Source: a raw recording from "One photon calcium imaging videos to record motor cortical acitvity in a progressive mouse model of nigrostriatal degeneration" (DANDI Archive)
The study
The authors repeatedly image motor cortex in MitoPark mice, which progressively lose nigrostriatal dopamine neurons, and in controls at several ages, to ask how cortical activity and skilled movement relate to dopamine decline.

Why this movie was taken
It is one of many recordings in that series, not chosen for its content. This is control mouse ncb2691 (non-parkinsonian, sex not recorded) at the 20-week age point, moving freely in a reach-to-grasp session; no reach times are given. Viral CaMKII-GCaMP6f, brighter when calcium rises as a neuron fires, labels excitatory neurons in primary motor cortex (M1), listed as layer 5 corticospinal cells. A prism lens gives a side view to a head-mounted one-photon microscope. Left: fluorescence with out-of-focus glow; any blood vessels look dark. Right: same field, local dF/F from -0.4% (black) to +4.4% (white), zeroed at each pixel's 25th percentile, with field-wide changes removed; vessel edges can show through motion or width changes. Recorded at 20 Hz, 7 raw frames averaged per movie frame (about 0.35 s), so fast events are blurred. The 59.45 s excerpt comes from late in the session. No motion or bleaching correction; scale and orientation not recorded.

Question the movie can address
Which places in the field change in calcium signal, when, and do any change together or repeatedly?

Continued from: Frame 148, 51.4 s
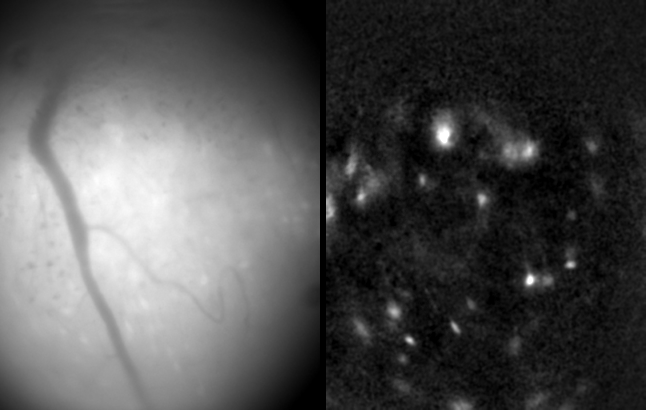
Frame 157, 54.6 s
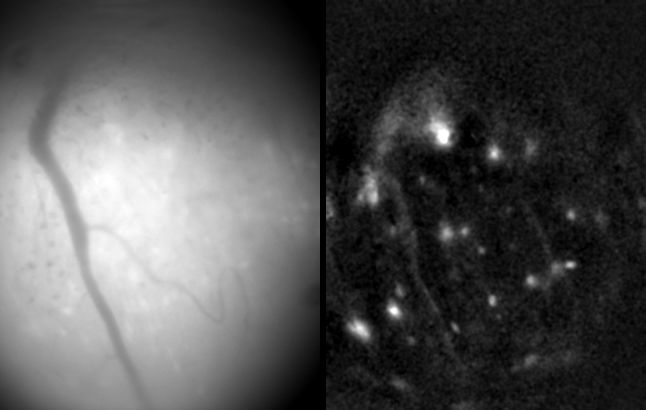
The movie's broadest recruitment builds here, with about twice the usual number of sources active at 52–54 s, and activity then passes among close neighbours instead of ending together. Two cells on the outer side of the lower vessel strengthen by 53.2 s and remain active at 54.6 s, while an elongated one beside the vessel on the branch side peaks around 52.5 s and weakens. The neuron below the thin branch re-engages from 52.1 s and peaks around 53.5 s. Another above the branch is bright only at 51.8–52.8 s, probably a short burst; it sits where a similar burst occurred at 18 s, so the same cell fires alike half a minute apart. Shared input could explain the overlapping activity, but durations diverge.

Above the branch, a compact source linked to a smaller one by a thin process, probably a dendrite, leads at 53.2–53.9 s; a neighbour overtakes it by 54.6 s. One far-loop cell likewise fades as its often-active neighbour brightens at 53.9 s.

The cell near the upper vessel stays strong throughout, probably through repeated firing, as the group beside it narrows to one persistent source. At 53.9 s the whole field shifts sideways and the vessel darkens, and the hook is also bright; it has appeared with a pale vessel too, so it does not track the vessel's changes.

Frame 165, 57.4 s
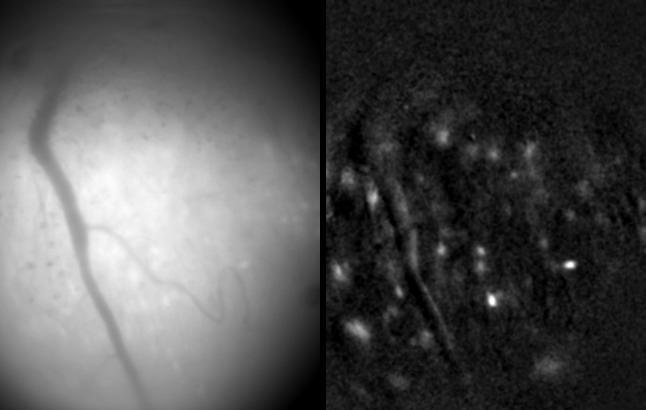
The broad activity narrows to two dominant neurons, one below the thin branch and one beside its far loop, at the same positions as the pair that burst together at 33–38 s. They converge from different histories: the loop-side cell stays active throughout as its neighbours fade, whereas the lower cell dims at 55.6 s, recovers by 56.3 s and is strongest at 57.0–57.4 s. Shared input could contribute, but renewed firing in the lower cell alone would also explain the overlap.

The cell near the upper vessel declines over about two seconds with a nearby companion, probably as firing slows. On the outer side of the lower vessel, one cell falls steadily from 55.3 s while its neighbour persists longer; a row of small sources appears by 55.6 s and fades by 57.0 s. The brightest of the row at 55.6 s is at the site of the lower-vessel cell that fired at 2–4, 8, 16 and 43 s.

On the outer side of the vessel's bend, a diffuse patch resolves into two compact sources, strongest around 56.0 s. They are probably neurons, although they weaken as the vessel turns from dark to pale, so movement or altered absorption may contribute. The hook again accompanies a dark vessel at 56.3 s.

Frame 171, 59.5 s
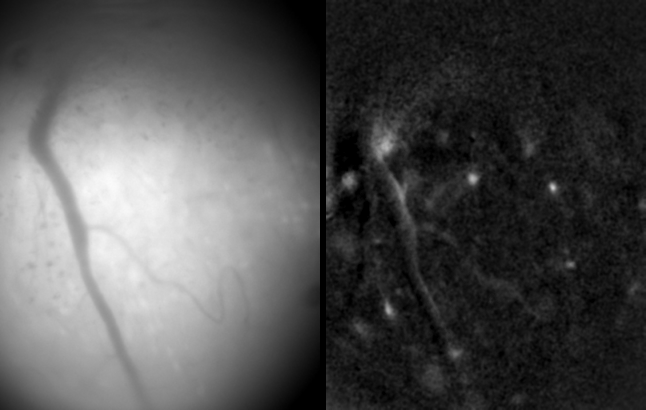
The population falls almost silent at 58.8 s, then begins to stir again as the movie ends. The two dominant neurons separate once more, showing that they share active periods without being tightly locked. The cell below the thin branch falls to about half between 57.4 and 58.1 s and is nearly dark by 59.1 s, whereas its loop-side counterpart outlasts it and remains weakly active at 59.5 s. A neighbour that joined the loop-side cell at 58.1 s has itself faded by 59.1 s.

A tight group near the branch flares briefly at 58.1 s and is nearly gone by 58.8 s, probably after short bursts. By 59.5 s two compact cells above the branch and one on the outer side of the lower vessel have strengthened, so activity is already resuming in other neurons.

On the outer side of the bend, one of the two earlier sources builds until 58.4 s and stays compact through the vessel's change from dark to pale, supporting a neuron. The hook peaks at 59.1 s, then broadens into a glow as the vessel and thin branch turn pale together. The field hardly moves sideways during this, which leaves a focus shift or reduced blood absorption as likelier causes.

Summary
Excitatory M1 neurons, listed as corticospinal, fire in bursts that admit calcium and brighten GCaMP6f. The signal then decays as calcium is cleared. Here firing formed a sparse, constantly changing pattern rather than a travelling wave. From one dominant cell at 0.0 s, activity passed among small groups, some cells fading within a second and others, such as the upper-vessel cell of 13–21 s, staying active for several seconds.

Broad activity came around 14.3–15.0, 24.5–25.2, 44.4–45.8 and, most widely, 51.8–56 s, with about 14 to 21 sources active at once. Around 42–44 s and at 58.8 s almost none were. The number active varied more than independently timed cells would produce, so shared drive or state probably contributes, but onsets within 0.7 s were no denser than chance, so there is no evidence of tight synchrony.

The vessel's alternation between dark and pale mostly accompanies sideways shifts of the whole field, up to about 4% of the vessel's width, while its width varied by only 1–2%. The hook at its bend is different: a branching path of fixed shape, unrelated to those shifts, brightening some 15 times, usually at one end before the other. A capillary briefly carrying fewer red cells would fit, but a neurite or focus change is not excluded.

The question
Largely answered for place and timing. Calcium signals changed at many compact sites around the thin branch, its far loop and both sides of the vessel. Many recur at the same place, since the field never drifted by more than a small fraction of a cell. A far-loop cell and one below the branch fired together near 19, 23, 31, 34, 37–38 and 57 s, more closely than chance, yet they often ended separately. A lower-vessel cell fired at 2–4, 8, 16, 43 and 55.6 s, one above the branch at 15, 20, 22 and 26.6 s, and another at 18 and 52.5 s. Two cells above the branch rose together at 41.6 and 44.4 s. Cells therefore repeat and overlap, but fixed ensembles are not shown. One-photon blur means some sites may mix neighbouring cells. One control excerpt without reach times cannot address movement or dopamine decline.

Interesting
1. Quiet spells give way to broad recruitment (42.3 to 44.4 s, 47.6 to 51.8 s). This could reflect movement bouts or changes in arousal. I am fairly sure of the pattern and unsure of its cause; removal of field-wide changes could hide shared activity. Align extracted cell traces with video of the paw and body.

2. Thin processes brighten with adjoining sources, then often fade first (14.0–14.7, 25.2–25.9 s). They could be dendrites invaded by back-propagating spikes; in layer 5 of visual cortex, calcium events also rise and decay faster in dendrites than in somata (PMC6974354). Confidence is moderate, since focus shifts could contribute. Fast two-photon imaging of sparsely labelled cells would test this.

3. One pair shares active periods but not their endings. Corticospinal cells projecting to the same spinal zone are more synchronous in slices (PMC6757377), so a common target could be one reason; common input is another. Confidence is low. Retrograde labelling of spinal targets with motion-corrected source separation over whole sessions would test this.

